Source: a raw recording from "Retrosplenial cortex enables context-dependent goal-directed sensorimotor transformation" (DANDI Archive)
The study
Thirsty head-fixed mice learn to lick for water within 1 s of a 3 ms single-whisker deflection, but only during one of two background noises, which alternate every 20 trials; licking after a 10 ms tone is always rewarded. The authors ask how context changes cortical activity between sensation and movement.

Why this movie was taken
It is one recording of many in the collection, not chosen for its content. Awake female mouse RD045, left dorsal cortex through the cleared skull, widefield; GCaMP6f in layer 2/3 excitatory neurons (line inferred). Brighter means more population calcium, but blood volume also alters brightness; single cells are not resolved. One dF/F panel, black -3.2% to white +3.2%, each pixel's 25th percentile subtracted. Anterior right, lateral up, midline along the bottom; the top right corner is outside the brain. Pixels 27.8 µm; 200 frames, 0.15 s apart (15 raw frames averaged), 0-29.85 s, lightly smoothed; no haemodynamic, motion or bleaching correction applied here. Brown noise (whisker unrewarded): 2.9 s whisker deflection, first lick ~3.3 s, no water; 13.0 s tone, first lick ~13.4 s, water; 19.9 and 28.3 s no-stimulus trials, no lick response. Other movements are not listed.

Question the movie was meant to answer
Does brightness across dorsal cortex change around the whisker, tone, licking and no-stimulus events, and if so where and when?

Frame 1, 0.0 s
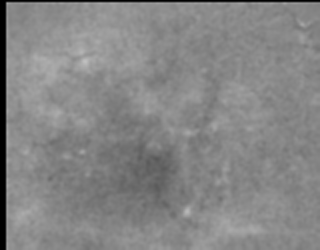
The dorsal cortex of this awake mouse is near its quiet baseline, about 3 s before the first whisker deflection. The signal comes from layer 2/3 excitatory neurons, whose GCaMP6f brightens when spiking lets calcium in; each point pools many cell bodies and their neurites. From other work, a whisker deflection travels through brainstem and thalamus to the contralateral barrel cortex within tens of milliseconds, then reaches secondary somatosensory and whisker motor cortex. Licking engages frontal and orofacial motor areas, while a tone should first drive auditory cortex, at or beyond the lateral edge of this view. The experiment asks how far whisker activity spreads when brown noise signals that it earns no water, and how this compares with rewarded tone trials.

Most of the sheet sits close to each point's own 25th percentile, with no strong focus in the lateral or frontal areas. Activity is not uniform, though: a medial patch midway along the hemisphere, probably limb or trunk somatosensory cortex, lies roughly 1% lower, while posterolateral cortex is slightly higher. That could be ongoing fluctuation in local firing or a difference in blood volume, which absorbs light. Small bright spots and thin curved lines probably follow vessels or slight movement rather than neurons.

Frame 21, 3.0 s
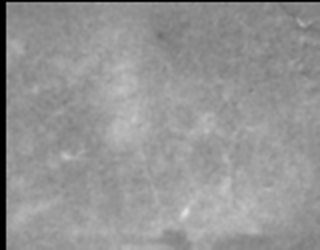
Layer 2/3 cells in lateral parietal cortex have become more active about 0.1 s after the whisker deflection and before the first lick. A diffuse band, up roughly 0.5%, now runs mediolaterally through the expected places of primary and secondary whisker somatosensory cortex; it was absent just before. In other work, a C2 whisker deflection first activates these same two areas (PMC8285666), so thalamic input driving barrel neurons fits. In a no-lick trial from another recording of this mouse, the same region rose by a similar amount at the same delay, while central cortex did not.

One trial cannot settle the link, because patches this strong also arise spontaneously. Before any stimulus, activity spread widely from about 0.9 s and reached 2% in posterior cortex at 1.35 s, and a compact focus near auditory cortex reached 2.5% at 2.1 s. These could be spontaneous waves, perhaps tied to unlisted whisking. Medial frontal cortex, including whisker motor territory, also rises by about 0.5% in this frame, but diffusely, so spread from sensory cortex cannot be told from a shared arousal or movement signal.

The low medial patch recovered over the first 1-1.5 s, so it was a passing fluctuation, neuronal or vascular.

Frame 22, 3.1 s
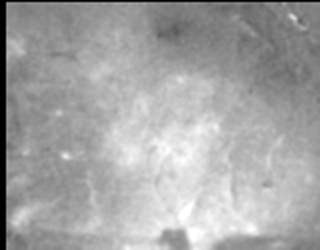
Layer 2/3 populations across medial cortex have become active together within one 0.15 s step, about a quarter of a second after the whisker deflection and just before the first recorded lick at ~3.3 s. The signal jumps by about 2% in what is probably limb and trunk somatosensory cortex and 1-1.5% in neighbouring medial motor cortex, while the putative barrel part of the earlier band gains only about 0.4%. Whisker input may be spreading through corticocortical connections, but the mouse is probably also starting to move its body, face or whiskers, bringing motor commands and sensory feedback. Sharper vessel edges anterolaterally and along the midline suggest movement has begun. In a GFP mouse whose signal ignores calcium, broad brightening of 1-2% also occurs, but its fastest steps are about 1% per frame; the central jump here is twice that, so calcium probably dominates it, whereas the weaker surround is less secure.

The expected tongue/jaw and anterolateral motor areas rise too, by about 1%, as part of this broad wave and without a separate peak. Only the far anterolateral rim, at or beyond the edge of the brain, falls. Posterior cortex changes little, so this is not a uniform brightening.

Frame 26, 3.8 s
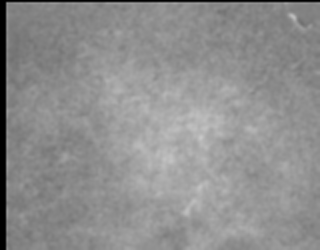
The medial wave peaked around the first lick and had more than halved half a second later. Layer 2/3 activity concentrated in what is probably limb and trunk somatosensory cortex, where the signal reached the top of the display range (at least 3.2%) at 3.3-3.5 s while the medial motor rise was already fading. A weaker patch also appeared posterolaterally, next to secondary whisker cortex. By 3.6 s the peak had fallen to roughly 2%, and now a diffuse central elevation of about 1.3-1.5% remains.

The focus on probable body cortex around the lick favours movement and its sensory feedback over a pure whisker response, although delayed whisker input could contribute. Firing probably dropped sharply, letting cells clear calcium; brain movement or blood absorption may have added to the fall. Vessel-like edges sharpened anterolaterally at 3.5 s, then faded, consistent with movement.

Tongue/jaw somatosensory and motor areas and anterolateral motor cortex stood about 1-1.3% above their pre-stimulus level at 3.3 s and fell with the rest. Lick-related frontal activity may therefore be present, but only as the flank of the broad wave, with no focus of its own.

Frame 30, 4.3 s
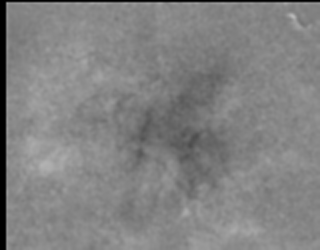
Central cortex has swung from slightly above baseline to about 1% below it, roughly a second after the peak around the first lick. The fall began at 4.1 s as faint patches, joined by 4.2 s and deepened sharply by 4.3 s, covering probable limb and trunk somatosensory cortex and reaching anterolaterally. This is probably at least partly vascular: in other work, active neurons trigger arteriole dilation within about a second, and the added blood absorbs light. Thin dark branches like vessels inside the dip support this, although slight movement could sharpen them. Layer 2/3 firing may also have dropped below its usual level, and this uncorrected signal cannot separate the two.

As the centre fell, posterolateral cortex held a weak elevation that peaked around 4.1-4.2 s, and by 4.3 s a faint posterior patch, possibly visual cortex, remained. These could be ongoing activity linked to movement or arousal. Frontal cortex stays near baseline.

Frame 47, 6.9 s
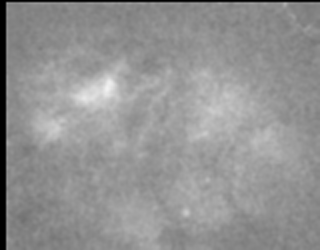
Several separate layer 2/3 populations have become active with no listed stimulus, ending a period of low signal. After 4.8 s the dip spread from central into posterior cortex, reaching about 1% below baseline by 5.3 s. It cleared anterolaterally first, lingering in posterior and mediocentral cortex until about 6.0 s. Slow blood-volume change after the lick-related activity probably contributed, but the dip now extends well beyond the earlier peak, so a broad lull in firing is also plausible.

By 6.5 s patches had risen across posterolateral, central and medial cortex. By 6.9 s activity had sharpened into a posterolateral focus of roughly 2.5-3%, possibly barrel cortex, with a weaker patch behind it and a broad, fainter rise more anteriorly, while the medial patches were waning. This fast, patchy rise suggests neuronal calcium, perhaps from unlisted whisking or a spontaneous wave. Its strength without a whisker stimulus further weakens the link between the earlier, fainter band and the deflection.

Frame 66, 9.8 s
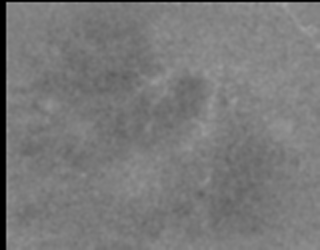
Spontaneous activity keeps moving between layer 2/3 populations, then gives way to another lull, all without a listed stimulus or lick. The posterolateral focus faded over about a second, its weakening signal shifting medially by 7.8 s while the anterior patch also died away. A new focus emerged further forward by 8.4 s, close to the expected place of tongue/jaw somatosensory cortex, and reached roughly 1.5-2% at 8.9 s. At 9.15 s a much wider population joined within one 0.15 s step: central cortex, probably limb and trunk, rose by about 0.8%, with foci up to 1.9%, in a pattern resembling the surge before the first lick. By 9.3 s it was already waning, with a small separate posterior spot. This sequence could be a travelling wave, or neighbouring areas activated in turn by unlisted facial and body movements.

Now posterolateral, central and anteromedial cortex lie roughly 0.5% below baseline. Thin branches that coincide with the arterial tree run slightly bright through the central dip, so its pial arteries hold no extra blood. Reduced firing is therefore at least as likely as blood absorption, although smaller vessels could still contribute. The anteromedial dip follows only a modest rise there, leaving reduced firing plausible too.

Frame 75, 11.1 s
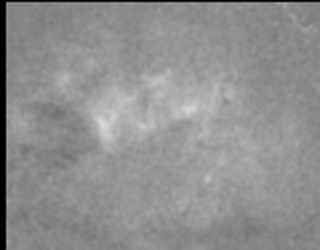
Layer 2/3 activity begins in orofacial and frontal cortex and is then joined by a band in somatosensory cortex, still about 2 s before the tone and without a listed lick. From 10.2 s two patches rose out of the lull: one near the expected tongue/jaw somatosensory area, the other between tongue/jaw motor and anterolateral motor cortex. Both stayed roughly 1-1.3% up through 10.8 s. At 10.95 s a band running from whisker to tongue/jaw somatosensory cortex brightened within one 0.15 s step, by about 1% or more at its whisker end, with foci near 2% at 11.1 s; the frontal patch was still about 0.8% up then. So large and local a change suggests mainly calcium. Unlisted facial movement followed by sensory feedback could produce this order, but so could a spontaneous wave; orofacial activity here therefore need not mean a rewarded lick.

Posterior cortex, possibly visual, meanwhile fell about 1% by 10.2 s, partly recovered at 10.5 s, and fell again by 10.8 s. Such quick reversals fit poorly with slow blood-volume change alone, so reduced firing probably contributes. Bright branching lines between 10.2 and 10.8 s follow pial vessels and probably mean that these hold slightly less blood than at baseline.

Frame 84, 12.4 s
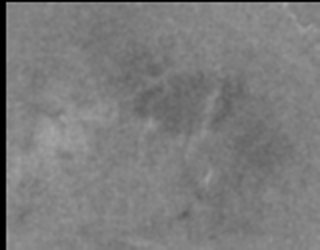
Layer 2/3 activity gathers into one compact population and then collapses, leaving central cortex below baseline about 0.6 s before the tone. By 11.4 s the broad band had given way to a rounded focus in central-lateral somatosensory cortex, between the expected whisker and tongue/jaw areas, which held roughly 2% through 11.6 s. It broke into weaker patches at 11.7 s, and only a small remnant further forward, near tongue/jaw cortex, was left at 12.0 s. Such quick concentration suggests synchronous local firing, perhaps from unlisted limb or facial movement, or a spontaneous wave.

By 12.3 s this territory lay roughly 0.7% below baseline, under a second after its peak. A dip in probable orofacial motor cortex was already visible at 12.0 s, following the earlier frontal activity. Delayed blood absorption could explain this rise-then-fall, but branches of the pial arterial tree run bright across the dip, as if holding less blood than usual. That favours reduced firing, or blood in smaller vessels, over arterial dilation.

Posterior cortex meanwhile recovered to slightly above baseline. The tone will therefore arrive on an uneven, still-changing cortex, so a later rise centrally may be partly recovery.

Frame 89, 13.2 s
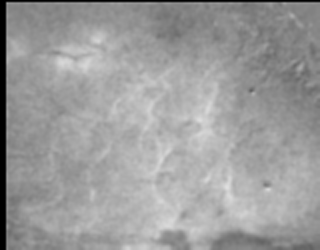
Layer 2/3 populations across much of dorsal cortex become active together about 0.2 s after the tone and before the first recorded lick at ~13.4 s. A small posterolateral focus came first, absent at 12.8 s but present at 12.9 s and brighter by 13.2 s. It lies at the expected place of auditory cortex, although each frame spans 0.15 s, so whether it began just before the tone is unclear, and a stronger focus arose at the same spot at 2.1 s with no tone.

By 13.1 s the central dip had filled in, with a patch of about 1.4% in somatosensory cortex between the whisker and tongue/jaw areas. One step later, the signal rose roughly 1-1.5% across central and medial cortex and into frontal cortex, reaching whisker, tongue/jaw and anterolateral motor areas, and less in posterior cortex. Recovery from the dip cannot explain so wide a rise. Arousal, licking preparation and early body or face movement probably contribute. Broad steps approaching 1% also occur in a GFP mouse without any calcium signal, so blood and movement may add to the weaker parts.

The mouse has probably moved: sharp vessel edges and dark-bright relief appear anterolaterally and along the midline, making local amplitudes there unreliable. Orofacial motor areas rise by about 0.8% in this step but form no separate focus. Compared with the whisker trial, the pre-lick rise is broader.

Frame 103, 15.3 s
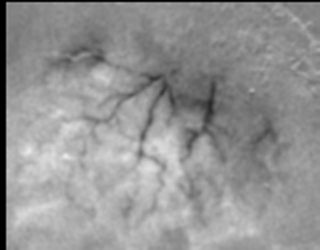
Layer 2/3 cells in probable limb and trunk somatosensory cortex become strongly active around the first lick, and the local blood supply then appears to respond. From 13.4 to 13.8 s the signal reaches the display ceiling (at least 3.2%) across a wide central focus, with weaker lateral and posterior patches; tongue/jaw and anterolateral motor areas also stand 1-2% above their pre-tone level. This resembles the whisker-trial lick in place and timing but is larger, favouring licking, body movement and sensory feedback. By 14.0 s it is fading, and by 14.3 s only a smaller, more medial focus remains. Central and medial tissue then rises again, to about 1.5% or more by 15.0-15.2 s, suggesting renewed activity, perhaps from continued unlisted licking.

A dark branch appears within the former peak at 14.3 s. By 15.3 s darkening follows a branching tree up to larger lateral trunks. These are probably pial arteries dilating, with more blood absorbing light; in awake mice, dilation travels upstream along pial arteries (PMC7481125). This strengthens the vascular explanation for the dip at 4.3 s, which followed the same branches.

Posterior cortex dips at 14.0-14.3 s, then rises above baseline between the vessels. Anterolateral relief suggests brain movement through about 15.0 s, which could hide an orofacial focus.

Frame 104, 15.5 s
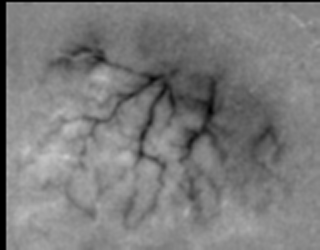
The pial arteries probably keep dilating about 2 s after the calcium peak around the rewarded lick, while the layer 2/3 population between them quiets. In one 0.15 s step the tree's trunks darken towards the display floor (about -3%), and finer branches become continuous across probable limb and trunk cortex towards the midline. In awake mice, pial arteries reach their widest 1.3-2 s after a brief whisker stimulus begins (PMC7481125); a longer response here would fit the renewed activity near 15.2 s. Darkening now shows both at the lateral trunks and in these medial branches, so these frames don't establish a direction of spread.

Between the vessels, central tissue falls by about 1%, from roughly 1% above baseline to near zero, and medial cortex falls similarly. So fast a fall suggests that the renewed firing is ending and calcium clearing, although blood filling smaller vessels could contribute. That fall also darkens the overlying branches, so not all of their change need be dilation. Posterior cortex stays slightly elevated, and a diffuse dip deepens anterior to the tree, probably mixing blood absorption with reduced firing. Anterolateral relief has faded, so brain movement is probably small, yet still no orofacial focus appears.

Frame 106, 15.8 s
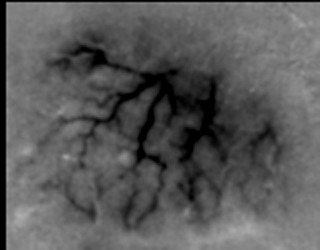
The tissue around the pial arteries now falls below baseline, probably because added blood is absorbing light just as layer 2/3 calcium clears. Over 0.3 s, probable limb and trunk somatosensory cortex drops from near zero to roughly 1.6% below baseline, repeating at larger scale the rise-then-fall seen after the first lick. Far frontal and lateral edges stay near baseline, so this is a regional change and not a drop in illumination.

The lateral trunks and main branches reach the display floor and look wider, consistent with continuing dilation about 2.4 s after the rewarded lick. Clipping exaggerates that width, however, and the fine branches near the midline darken by about as much as the tissue beside them, so they add little evidence for extra dilation.

Posterior elevation disappears, leaving a small posteromedial patch. A band along medial frontal cortex, near the midline, stands slightly above baseline: it brightened by about 0.3% for one frame at 15.6 s and then fell with the rest. It looks pale mainly because the cortex beside it has darkened, and so brief a flicker at the midline could be movement or a vessel, so it is not good evidence of renewed motor firing.

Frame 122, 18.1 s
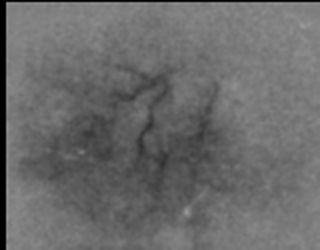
The vascular response to the rewarded lick peaks and then largely reverses, as the pial arteries probably constrict back and blood volume falls. At 16.2 s probable limb and trunk somatosensory cortex, tissue as well as vessels, reaches the display floor (-3.2% or lower), so the true trough is hidden. It stays almost as deep until about 16.8 s, more than 3 s after the calcium peak. That is later than the 1.3-2 s reported for pial arteries after a brief stimulus (PMC7481125); the renewed activity near 15.2 s, or continued unlisted licking, may have prolonged it, and blood in small vessels may also lag.

Recovery is fastest between 17.0 and 17.4 s. Tissue between the arteries returns to roughly -1.2 to -1.7% while the main trunks remain darker, and a short medial segment of the central artery lingers through 17.7 s. By 18.1 s the arterial tree is still traceable, but only about 0.3% darker than the tissue around it.

Central, posterior and medial cortex now hold a diffuse dip of about 0.5-1%, extending beyond the arterial branches. Residual capillary or venous blood could explain it, as could low layer 2/3 firing. The pale medial frontal band has faded.

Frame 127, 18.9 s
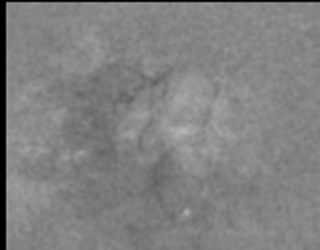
Layer 2/3 activity returns to probable limb and face somatosensory cortex as the blood-volume response continues to subside, about 1 s before the no-stimulus trial and with no listed lick. The pial arteries fade steadily to thin traces by 18.9 s, probably as they constrict back, and the central tissue climbs from about 1% below baseline to near zero.

Between two arterial branches, a compact focus appears at 18.5 s, near the expected tongue/jaw somatosensory area, and sharpens to roughly 1% above baseline at 18.6 s. By 18.9 s the elevation is broader and its brightest part lies more medially, as if activity had spread or a neighbouring population had joined. A weaker posterolateral patch, at secondary whisker cortex or the auditory border, appears from 18.3 s and is fading by 18.9 s. Falling blood volume would lift the signal too, but these local, shifting foci suggest calcium, perhaps from unlisted movement or a spontaneous wave.

A shallow dip persists posterior to the arteries and in a medial wedge, from residual blood or low firing.

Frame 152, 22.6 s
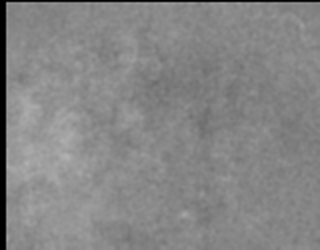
The cortex passes through the no-stimulus trial at 19.9 s without the large central rise seen around both licks. Over the following two seconds, layer 2/3 signal changes by no more than about 0.2% between successive frames in central cortex and stays within roughly 1% of baseline nearly everywhere, and no vessel relief suggests movement. This fits those earlier rises belonging to stimulus, licking and body movement.

The blood-volume response finishes: only a short lateral arterial segment remains at 19.5-20.1 s, and it is barely traceable by 20.7 s, about 7 s after the rewarded lick. The posterior dip and then the medial wedge fill in alongside, so residual blood probably contributed to both.

Weak spontaneous activity continues. A posterolateral patch near auditory cortex, already up before the trial, broadens by 20.7 s, a small central focus appears at 21.3 s, and another near the posterior edge, perhaps visual cortex, reaches about 1.5% at 21.5 s. By 22.6 s only a diffuse posterior elevation remains, while central to anterolateral cortex has dropped by about 0.5% to its baseline without arterial branches, making reduced firing plausible.

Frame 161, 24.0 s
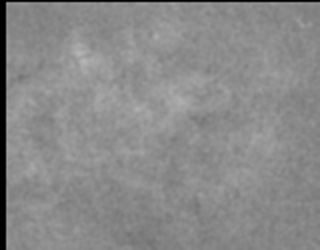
A small patch of layer 2/3 activity appears to travel through central cortex with no listed stimulus or lick. It begins as a faint patch in probable limb or trunk somatosensory cortex at 23.4 s, lies further anterolaterally at 23.6 s, and sharpens to just under 1% above baseline at 23.7 s, near tongue/jaw somatosensory cortex. There it stops: through 24.0 s a peak stays in place while a diffuse elevation broadens laterally around it. This orderly shift over a few tenths of a second fits a spontaneous wave passed between neighbouring populations, though unlisted limb or facial movement could activate adjoining body maps in turn. Blood-volume change would rarely move so quickly, and no arterial branches appear.

The central dip deepens until about 23.1 s, and the wave then crosses its posterior side. Its rapid filling, also without arteries, supports low firing as a contributor. Posterior activity meanwhile wanes, apart from a brief weak patch at 23.6–23.7 s. A separate posterolateral focus of about 1% sharpens by 24.0 s at the expected place of auditory cortex, the spot that also brightened around the tone, although no tone is listed now.

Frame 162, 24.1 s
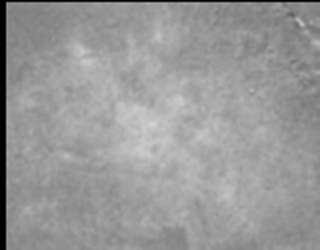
Layer 2/3 populations across central and medial cortex probably become active together within one 0.15 s step, with no listed stimulus or lick. The strongest part, roughly 1.5-1.8% above baseline, lies in probable limb and trunk somatosensory cortex, posteromedial to the small patch seen at 24.0 s. A weaker rise of 0.5-0.8% extends into medial frontal, whisker motor and orofacial motor cortex, while posteromedial cortex changes less. So wide and sudden a rise does not look like that patch simply travelling on; it may instead have been an early part of this larger event.

The mouse has probably started to move: sharp bright-dark vessel relief appears anterolaterally, as it did before both licks. Movement commands and sensory feedback, or arousal, could therefore drive a calcium rise, and its resemblance to the pre-lick rises means those need not be specific to licking. Calcium is less certain here than before the licks, however: the central step of about 1% is no larger than the broad steps in a GFP mouse, where only blood and movement can contribute. Brain movement makes anterolateral amplitudes unreliable, and a dark line now crosses the persisting focus near auditory cortex, probably a shifted vessel.

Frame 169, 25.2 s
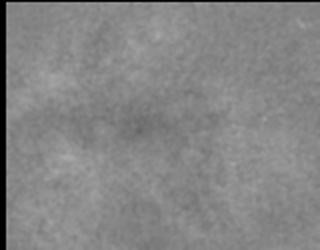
The layer 2/3 activation peaks in probable limb and trunk somatosensory cortex, moves medially as it wanes, and gives way to a central dip. At 24.3 s the central signal reaches roughly 2%, with a smaller posterior patch. By 24.4 s the lateral part is fading while the medial part stays bright, and at 24.6 s the strongest remnant lies more posteromedially. Neighbouring body maps may have been engaged in turn, or a wave may have spread. The vessel relief fades by 24.4 s, so the movement was probably brief and cannot explain the continuing shift. The same territory responds as around both licks, but more weakly, supporting a general movement or arousal contribution.

By 24.9 s most of the rise has gone. At 25.2 s the former lateral part of the peak lies about 0.5% below baseline, 0.9 s after its maximum. Early blood absorption fits this delay, but no arterial branches appear, so reduced firing is equally plausible. Weak posterior patches, possibly visual or parietal cortex, remain slightly elevated.

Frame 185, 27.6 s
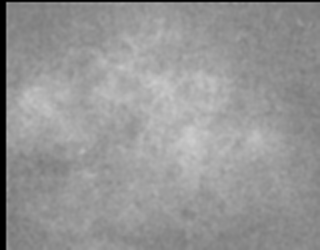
Layer 2/3 activity rebuilds in several separate populations and merges into a broad elevation about 0.7 s before the no-stimulus trial at 28.3 s, with no listed stimulus or lick. By 25.6 s the central dip has filled and a weak patch covers part of it. This quick reversal favours reduced firing over blood absorption for that dip, although renewed calcium could mask added blood. Faint vessel relief suggests a brief movement then.

A compact posterior focus follows at 25.9 s. At 26.4 s central and posteromedial cortex dip again, about 2 s after the 24.3 s peak. That delay suits blood volume, but no arterial branches show.

Anterior patches, probably face or limb somatosensory and motor cortex, strengthen by 26.9 s. By 27.6 s signal is up roughly 1% across lateral and central cortex, with posterior, central and probable motor foci. This slower build-up differs from the abrupt pre-lick rises; arousal or unlisted movement may drive it, while receding blood may add slightly. The coming trial therefore starts from an already raised cortex.

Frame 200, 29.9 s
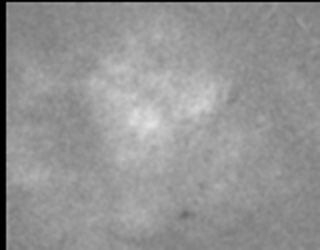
The no-stimulus trial at 28.3 s falls on the decay of an abrupt central activation that began before it. At 28.05 s, about a quarter of a second before trial onset, layer 2/3 signal rose across central and medial cortex within one 0.15 s step, reaching about 2% in probable limb and trunk somatosensory cortex. Slight vessel relief appeared anterolaterally, so the mouse had probably moved. The pattern resembles the pre-lick and 24.1 s rises, yet no lick or stimulus is listed, so movement or arousal is the likely source. It subsided through the trial, with no new rise in the next 0.8 s, leaving most of the cortex near baseline at 28.8-29.1 s. A posterior patch, possibly visual cortex, and a frontal focus faded with it.

A posterior dip then tightens into a rounded area about 0.6% below its surroundings at 29.4 s, partly overlapping the earlier patch, and has mostly filled by 29.9 s. Delayed blood absorption may contribute, but the quick recovery and lack of arterial branches suggest reduced firing too.

Activity returns at 29.4 s with an anteromedial focus, probably limb or motor cortex. By 29.9 s that focus has faded and two stronger ones, near 2%, lie more posterolaterally in probable limb cortex and laterally at tongue/jaw somatosensory cortex. At 1.6 s after trial onset, with no listed lick, this is probably spontaneous or tied to unlisted movement, again showing that central activation alone does not identify licking.

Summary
Layer 2/3 excitatory neurons admit calcium when they spike, so GCaMP6f brightens with population activity; active tissue then recruits blood, which absorbs light and darkens the same signal. The cortex was never quiet: patches rose and fell without listed events (1.35, 2.1, 6.9, 9.15, 11.4, 23.4-23.7, 29.9 s). After the 2.9 s whisker deflection, a weak band appeared over whisker somatosensory cortex at 3.0 s. Central-medial cortex, probably limb and trunk somatosensory, rose at 3.1 s, reached the display ceiling at 3.3-3.5 s around the first lick, and dipped by 4.3 s. After the 13.0 s tone, a broader rise began at 13.2 s and held the ceiling from 13.4 to 13.8 s. A branching tree, probably dilating pial arteries, was dark by 15.3 s. Tissue and vessels reached the display floor at 16.2-16.8 s, then recovered, with barely a trace by 20.7 s. Neither no-stimulus trial was followed by a central surge, but weaker ones arose without listed events at 24.1-24.3 s and at 28.05 s, just before the second trial.

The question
Partly. Brightness rose in central and medial cortex within about 0.25 s of both the whisker deflection and the tone, just before the first licks (3.1 and 13.2 s), and peaked around them (3.3-3.5 and 13.4-13.8 s). No frame in the second after either no-stimulus onset shows such a rise. Sensory and movement contributions cannot be separated: both stimuli were followed by licking, and similar events came at 24.1 and 28.05 s without either. The whisker band (3.0 s) lies over primary and secondary whisker cortex, and a no-lick trial in another recording of this mouse showed a similar rise there without the central one, so a sensory response is likely. The tone focus (12.9-13.2 s) lies at the expected auditory cortex, but that spot also lit at 2.1 and 24.0 s with no tone. Tongue/jaw and anterolateral motor areas rose by about 1-2% in both licking trials, within the broad wave and without their own peak. One trial per stimulus, all in brown noise, cannot test context.

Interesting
1. The rewarded lick was followed by a far stronger arterial response than the whisker-trial lick, although the signal reached the ceiling in both. Longer licking, reward arousal or a larger, clipped calcium peak could explain it: the tone-trial signal was clipped over twice the area and for longer, and rose again by 15.2 s. I am fairly sure of the difference, not its cause. Unclipped data, 405 nm or reflectance imaging, pupil and lick counts across many trials would test it.

2. The 24.1 and 28.05 s events resembled the pre-lick rises, with vessel relief suggesting movement. Central activation may therefore report general movement or arousal. Moderately sure of the resemblance, less of a calcium origin: a GFP mouse showed broad rises of 2-3%, with steps of about 1% per 0.15 s, without any calcium signal. Face and body video, regressed against a blood-corrected signal, would test this, as would deflections without licking.

3. A small patch shifted anterolaterally through central cortex at 23.4-23.7 s, then stayed in place. It could be a travelling wave, or neighbouring body maps activated in turn. Low confidence from one weak event; the unaveraged frames, with optical-flow analysis, mapped body areas and whisker and limb tracking, could separate these.

